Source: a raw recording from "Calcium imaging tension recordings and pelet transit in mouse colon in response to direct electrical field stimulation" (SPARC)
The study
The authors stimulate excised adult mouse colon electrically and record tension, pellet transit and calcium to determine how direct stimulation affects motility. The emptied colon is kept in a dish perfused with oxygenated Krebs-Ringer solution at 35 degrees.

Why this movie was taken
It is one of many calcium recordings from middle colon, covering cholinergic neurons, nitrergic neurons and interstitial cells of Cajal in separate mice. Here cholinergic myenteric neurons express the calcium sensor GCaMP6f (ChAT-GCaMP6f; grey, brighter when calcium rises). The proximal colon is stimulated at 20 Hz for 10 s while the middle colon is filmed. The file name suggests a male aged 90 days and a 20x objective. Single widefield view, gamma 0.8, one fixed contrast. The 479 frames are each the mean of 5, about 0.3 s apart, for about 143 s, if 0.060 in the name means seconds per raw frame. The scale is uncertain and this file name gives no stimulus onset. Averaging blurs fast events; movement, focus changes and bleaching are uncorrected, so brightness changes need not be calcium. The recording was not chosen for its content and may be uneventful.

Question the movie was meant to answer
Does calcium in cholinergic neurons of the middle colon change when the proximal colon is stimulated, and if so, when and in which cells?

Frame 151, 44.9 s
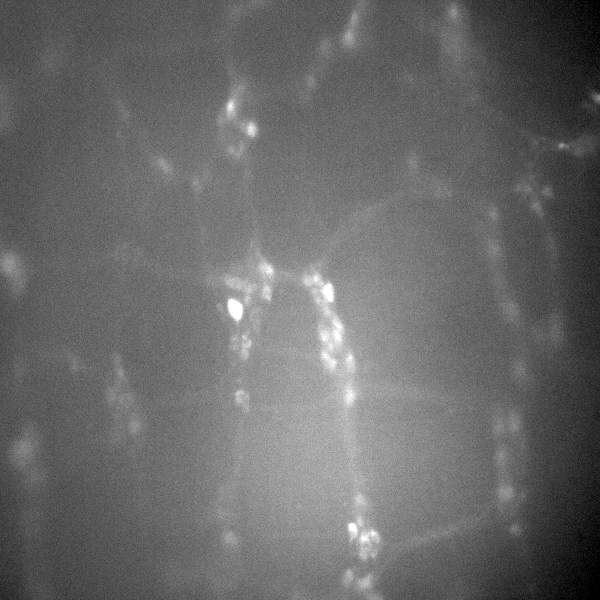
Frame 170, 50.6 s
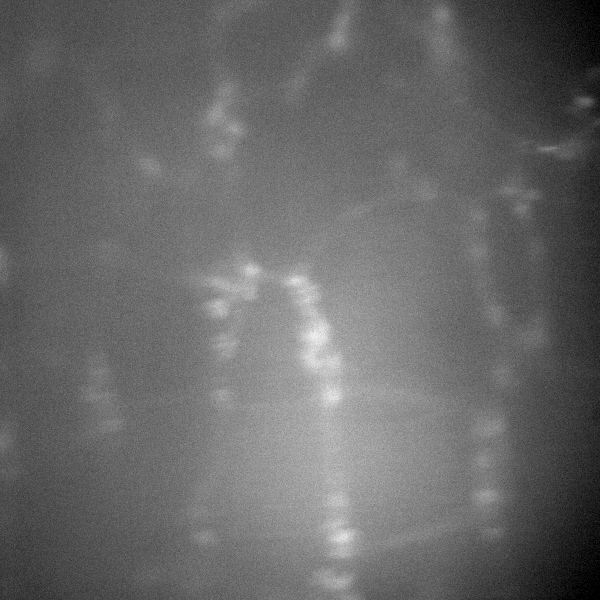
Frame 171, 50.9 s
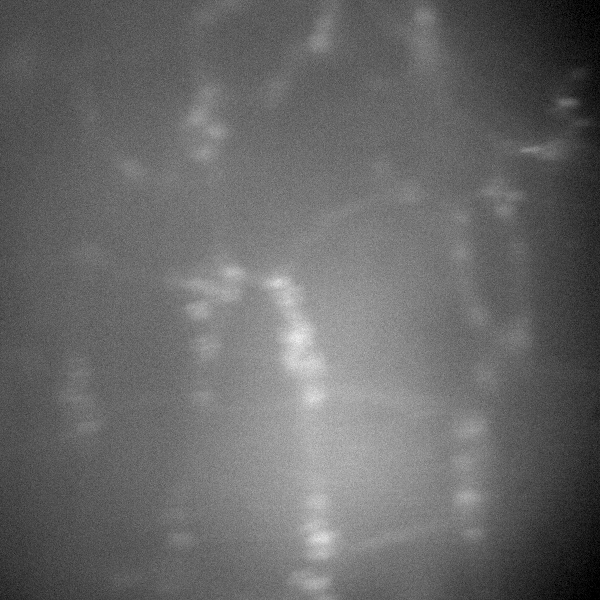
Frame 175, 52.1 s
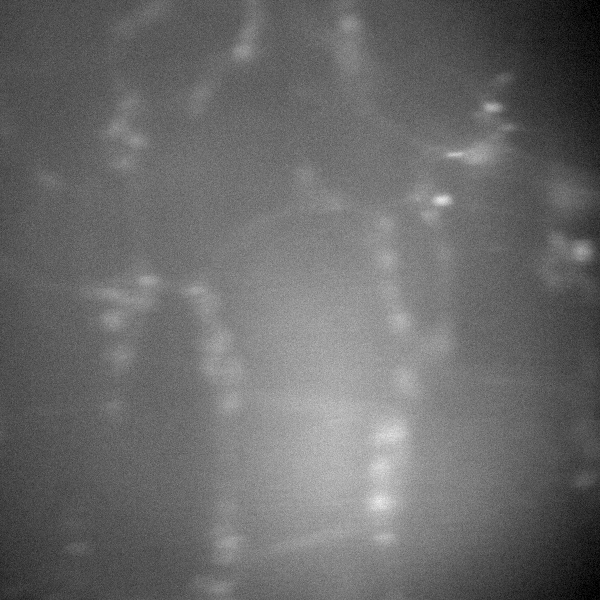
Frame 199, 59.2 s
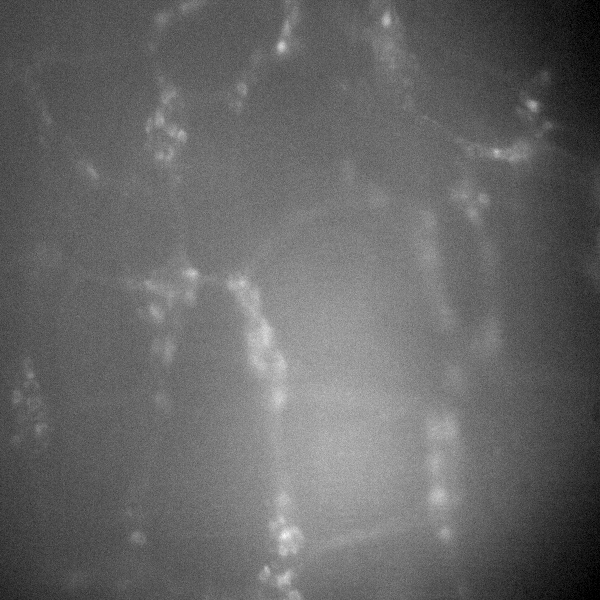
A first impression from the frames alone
One shared on-and-off episode in selected cholinergic neurons, the only coordinated event in the recording. Seen: at least seven somata in four ganglia brighten within about 1 s of 36.8 s while ring-like neighbours do not change. Most of those still active fall at about 48.5-50 s, and the large central soma stays uniformly bright in the 40.7, 44.9 and 48.8 s panels. Background and notes: the duration is close to a 10 s train, and sister recordings switch at almost the same frames. Inference: this is the descending response to proximal stimulation. The high signal outlasts 10 s by about 2 s in the longest cell, which could be slow calcium clearance, slow synaptic drive or an error in the assumed clock.

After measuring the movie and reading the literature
Distant shock switches on selected gut neurons
In this mouse colon recording, roughly one in ten to one in four tracked nerve-cell spots brightened together at the time when the far end of the gut should have been stimulated, which matches a response the likely source laboratory has already published.

First, the limits: this file has no stimulus trigger, no unstimulated control was offered, and the cause of the event is inferred.

What is seen is a step in selected cholinergic neurons. At about frame 124, cells in four neighbouring groups become bright while many beside them do not change. Nine of 81 tracked spots passed the strict test, against none at 34 of 47 comparison times and four at worst. A second tracker counted 14 of 51. Most of the strongest responders start at frames 124 to 126, though some are later. Averaging five raw frames blurs timing by about a frame but cannot produce a step in one cell and not its neighbour.

The switch-off is less secure. Of ten responders, four fall at frames 165-168 while nearby unresponsive cells stay flat, two stopped earlier, and four cannot be judged because of focus or noise. Contraction then blurs the picture.

Whether it is the only coordinated event is open. A brightening in the right ganglion during contraction looked like a second one, but correcting for uneven light removed it in eight of nine spots. The correction is too crude to show that nothing happened.

The onset repeats in all four other neuronal movies, with medians at frames 126-128. Few cells give an offset. Movement slows in some movies during this period and rises in one, so arrest is not general.

The likely source paper (PMC11937701) supplies the timing: 20 frames per second, two-minute videos, stimulation 30 s in. On that clock a displayed frame is 0.25 s, the train should run over frames 121-161, and the first response comes about 0.75 s later, close to the published 0.88 s. The supposed two-second overhang mostly disappears. The file name suggests a slower clock, so this remains an inference.

The same paper reports the biology: proximal stimulation always produced rapid responses in some but not all cholinergic neurons of the middle colon, often before a contraction beginning just after the train. Current spread is not excluded here; the paper's overlap with mucosal and stretch responses argues for a nerve pathway. Another study with closer oral stimulation found 97% of neurons responding (PMC8365335).

So the onset is real, stimulus-locking is the best explanation, and it is already published. Left over is a hint that some cells stop early and others last, in six measurable cells of one trial.

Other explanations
Rivals to stimulus locking share the remaining 10%.
1. Focus or movement artefact, about 1% for onset. Local tracking correlation is mostly above 0.8 and the neighbours stay flat. Larger for the offset: focus drifts from about frame 150 and two upper-ganglion responders cannot be separated from it.
2. Spontaneous episode or early motor complex, about 4%. Against: the same onset frames in 5 of 5 neuronal recordings. For: no sham, and soma 14 bursts alone later.
3. Another event locked to the protocol (for example handling or switching at 30 s), about 5%; not excludable without sham.
Rivals on mechanism, given stimulus locking (15% together):
4. Local mechanical activation, about 5%. Displacement speed in the main movie is unchanged (1.01 vs 1.03 px per frame). Movement evidence is mixed across movies: it falls in other7 (5.27 to 0.38), the Kit movie (4.76 to 0.32) and other2 (3.53 to 2.00), rises in other3 (1.15 to 2.19), and is near zero throughout in other8. Thus movement arrest is not a general feature.
5. Current spread to the middle colon, about 10%. Not excluded by the pixels. Against: only a minority of ChAT spots here respond. For: most tracked spots respond in the sister ChAT movie (41 of 53) and in two nNOS movies. The paper found the mucosal-stimulation response nicotinic-dependent and 74.5% overlap of rapid EFS responders with mucosal or stretch responders, which favours a pathway.
6. Slow calcium clearance or slow synaptic drive for the 2 s overhang: mostly unnecessary under the 0.25 s clock, not excluded for the residual.

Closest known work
Nearest: PMC11937701 (opened, parts read): same preparation, reporter, region, stimulus and result. Left over: only this recording's cell-by-cell switch-off (4 of 10 hold to the end, 2 of 10 stop early), which I did not find in the parts read.
PMC8365335 (opened, passages): ChAT-GCaMP6f colon, oral stimulation 5-6 mm away, 20 pulses at 10 Hz, 97% of neurons respond; shorter distance and train, nearly all cells.
PMC6391068 (opened, passages): Wnt1-GCaMP3, focal 20 Hz 2 s in the field, nifedipine; scattered responders.
PMC4639702 (not opened; abstract opening only): GCaMP3 with motion tracking.

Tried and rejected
Global alignment alone leaves false edges in the lower ganglion, so local tracking was used. The population percentile signal cannot date the offset in the main movie, other7 or other8 (steepest falls into 170, 172, 168), and finds no onset in the Kit movie. My earlier reading of right-ganglion brightening in the contraction as a second coordinated event was rejected for 8 of 9 spots by illumination correction. My earlier statement that three sister movies "drop at 164-165" is narrowed: two by steepest fall, other7 only a small step. In other2 the 124-164 level is not unique (rank 0.011). Many other2, other3 and other7 spots failed tracking (46 of 99, 73 of 133, 56 of 98 lost). Further searches found no second paper on this dataset.

